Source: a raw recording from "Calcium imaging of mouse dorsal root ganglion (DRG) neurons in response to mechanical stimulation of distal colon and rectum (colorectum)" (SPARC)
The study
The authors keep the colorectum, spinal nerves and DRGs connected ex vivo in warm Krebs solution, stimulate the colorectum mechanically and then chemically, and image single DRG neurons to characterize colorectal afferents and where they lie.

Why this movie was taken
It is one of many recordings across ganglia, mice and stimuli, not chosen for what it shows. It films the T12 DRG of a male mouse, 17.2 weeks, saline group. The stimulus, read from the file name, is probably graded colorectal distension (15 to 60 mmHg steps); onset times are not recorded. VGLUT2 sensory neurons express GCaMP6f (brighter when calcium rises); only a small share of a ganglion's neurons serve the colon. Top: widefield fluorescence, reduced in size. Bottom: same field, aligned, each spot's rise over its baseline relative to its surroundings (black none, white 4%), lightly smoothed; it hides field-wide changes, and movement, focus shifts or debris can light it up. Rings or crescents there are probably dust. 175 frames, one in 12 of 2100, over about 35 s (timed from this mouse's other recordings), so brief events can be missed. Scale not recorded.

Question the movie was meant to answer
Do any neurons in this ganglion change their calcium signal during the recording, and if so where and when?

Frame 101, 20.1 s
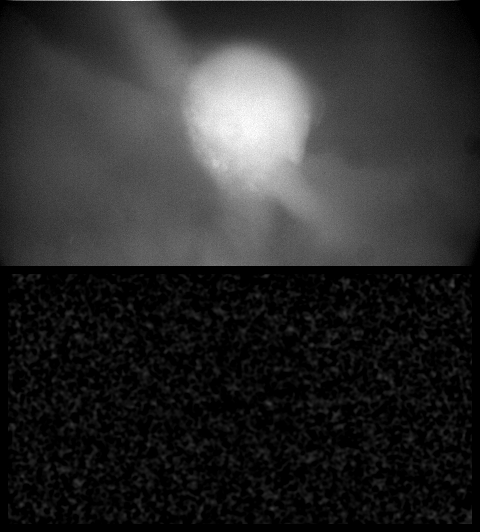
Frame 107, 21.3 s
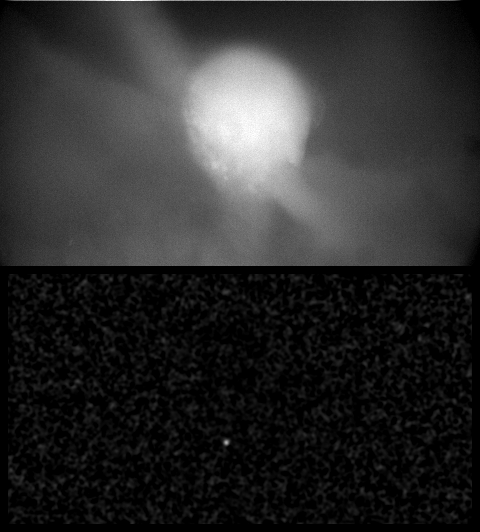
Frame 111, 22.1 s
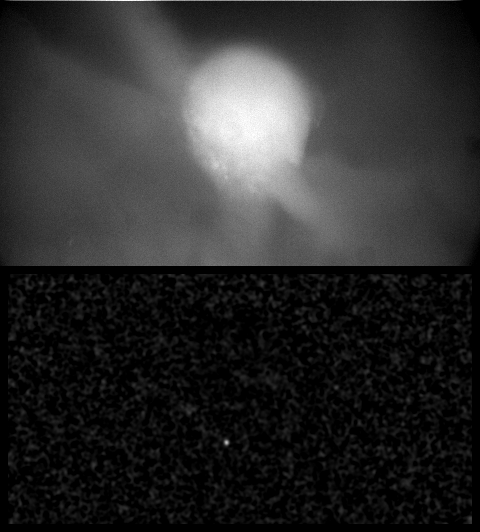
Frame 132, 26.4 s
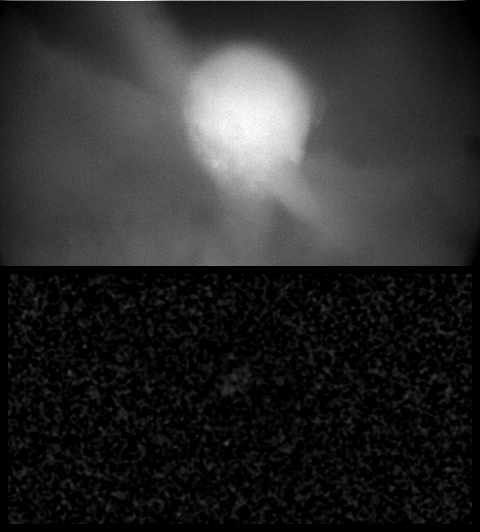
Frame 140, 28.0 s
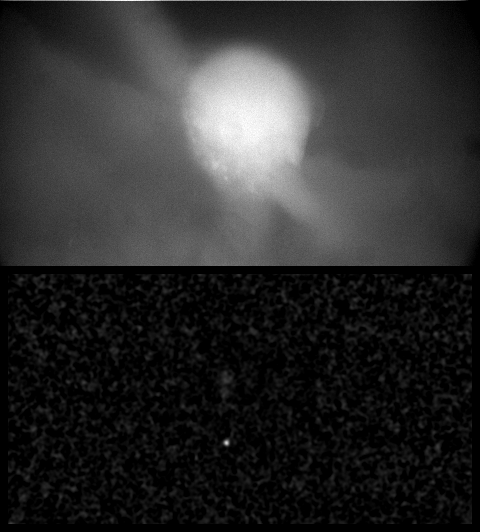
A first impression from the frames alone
The marginal neuron's calcium rises before the third and fourth tissue shifts, by a similar lead each time. Seen: after more than 11 s at baseline the signal lifts from about 20.5 s, before the shift at 21.1-21.3 s. It climbs again from about 27.0 s, before the shift at 27.8-28.0 s. Both rises begin while the tissue is still, at a fixed place, with bright neighbours dark in the map. Inference: a lead of about 0.6-0.8 s that repeats is hard to blame on movement. Gut pressure may build before the nerve visibly tugs the ganglion, which would make this a high-threshold afferent answering the two largest steps. The ganglion's displacement would then be a late marker of stimulus onset. Against a driven response: the cell was active before any shift, and two coincidences are few.

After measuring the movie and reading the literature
Early nerve-cell rises are probably chance timing
One sensory nerve cell does brighten just before two of the four likely gut-stretch steps, but it was already bright before any stretch, rose once in mid-step and skipped two steps, and other cells start in that pre-step window only as often as chance predicts, so the head start is most likely a coincidence.

First, what cannot be tested: there is no pressure trace and no repeat of this run, so the steps are inferred from tissue jumps, and the cause of this cell's activity is unknown.

The movie holds one convincing active cell at the margin of a T12 ganglion. It is visible in the unprocessed top panel, moves with the tissue unlike the dust marks, and brightens by 4-7% while three bright neighbours stay flat. Its signal is high for the first 4-5 s, decays, stays at baseline for about 11 s, then rises around frames 101-104, at 134-136, and at 146.

The first reader saw two of these rises come before a tissue shift. That is right: 2 of 3 rises, before 2 of 4 holds. What was missed is that the shifts come in pairs, near frames 42, 66, 75, 98, 106, 131, 139 and 163. Four holds of about 4.8 s, separated by gaps of about 1.6 s, match the published 5-s steps at 15 to 60 mmHg. A T12 ganglion from another mouse jumps at nearly the same frames, with displacement growing from hold to hold. The early rises therefore lie in the gaps, after one jump as well as before the next.

Is the lead biological? Probably not. The cell was most active before any step, stayed silent in steps 1 and 2, and rose once in mid-hold. The two rises are about 32 frames apart and the cycle is about 32.5, so the repeating lead is a single coincidence. Random placement gives it in 9% of trials, or 4% if rises are independent. The lead itself is soft, 0.5 to 1.3 s by method, with motion, map smoothing and sparse sampling blurring it.

In the two other T12 distension movies, 4 of 22 onsets fall 2-7 frames before a step, against 4.0 expected by chance, and none of 17 sites does so twice. In an L6 ganglion, 0 of 10 lit sites clearly leads, although some may be motion artefacts.

Against my reading: the 4% figure is suggestive, the signal is larger in steps 3-4 than in 1-2, the cell is flat in the shear movie, and in the main movie 3 of 7 onsets lead, two of them from this cell. An off-response, or a distension afferent with ongoing discharge, is not excluded.

The best reading is ongoing burst activity, of a kind already imaged in DRG neurons (PMC11017743); what is new is one example, in this one T12 cell. The passages read in the dataset's paper describe no such lead. A pressure trace and repeat runs would settle it.

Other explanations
1. High-threshold afferent firing as pressure builds, before the tissue moves (first reader): about 5%. For: two gap rises, more signal in steps 3-4. Against: active before any step; in L6, 9 of 10 lit sites reach 25% of their rise at 105-106, the jump being at 105-106, and the tenth at 109, though some of these sites may be motion. Jumps are sharp to about 1 frame, but a fixed pressure-to-movement delay cannot be tested without a pressure trace.
2. Off-response or rebound after release: about 10%. For: both rises follow releases (99, 132). Against: no rise after 2 of 4 releases (66.5, 163.5); strong activity before any step.
3. Distension afferent with ongoing discharge as well: about 7%. Compatible with the pixels; needs repeats.
4. Motion, focus or display artefact for the whole signal: about 3%. The rises are in the unprocessed top panel, grow within still periods, and neighbours are flat. Motion does distort frames 99-100, 132 and 139-140, and the map's temporal smoothing and the one-in-12 sampling blur onset times by a frame or more.

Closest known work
Nearest: PMC11017743 (opened, abstract and opening passage): spontaneous calcium transients in single L4 DRG neurons in vivo, GCaMP6s, inflammatory pain models. Same kind of event; differs in ganglion, indicator, preparation and disease state. Left as new: only one more example, in a T12 neuron ex vivo from a saline-group mouse.
PMC7991386 (opened, passages): same method and protocol, evoked responses and motion correction; no pre-step rise in what I read.
PMC6513768 (opened, passages): same approach in L5-S1 with 5-s steps; GCaMP6f returns to baseline in 1-2 s; no lead or ongoing activity in what I read.
PMC3791392 (opened, passages): ongoing calcium discharge in mouse colon spinal afferent endings under maintained stretch; endings, not somata.
PMC6288476 (opened, passages): review; muscular afferents respond to contraction as well as distension.

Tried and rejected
Tracking ganglion, trunks and dust separately. Shear movie, several y offsets: largest smoothed deviation 0.4-0.7% against 7.9% in the main movie, a case the measure detects; a small focus difference cannot be excluded. Lyr2_2 as simultaneous second camera: rejected, jumps at other frames. Onset census in three distension movies: leads at chance outside the main movie; the detector missed a Lyr2_2 site seen by eye at (77,283), onset about frame 101, which is not a pre-step lead. L6 as positive control: imperfect, noisy tracking and possible motion artefacts. Not possible: pressure record, all 2100 frames, repeats of this run.

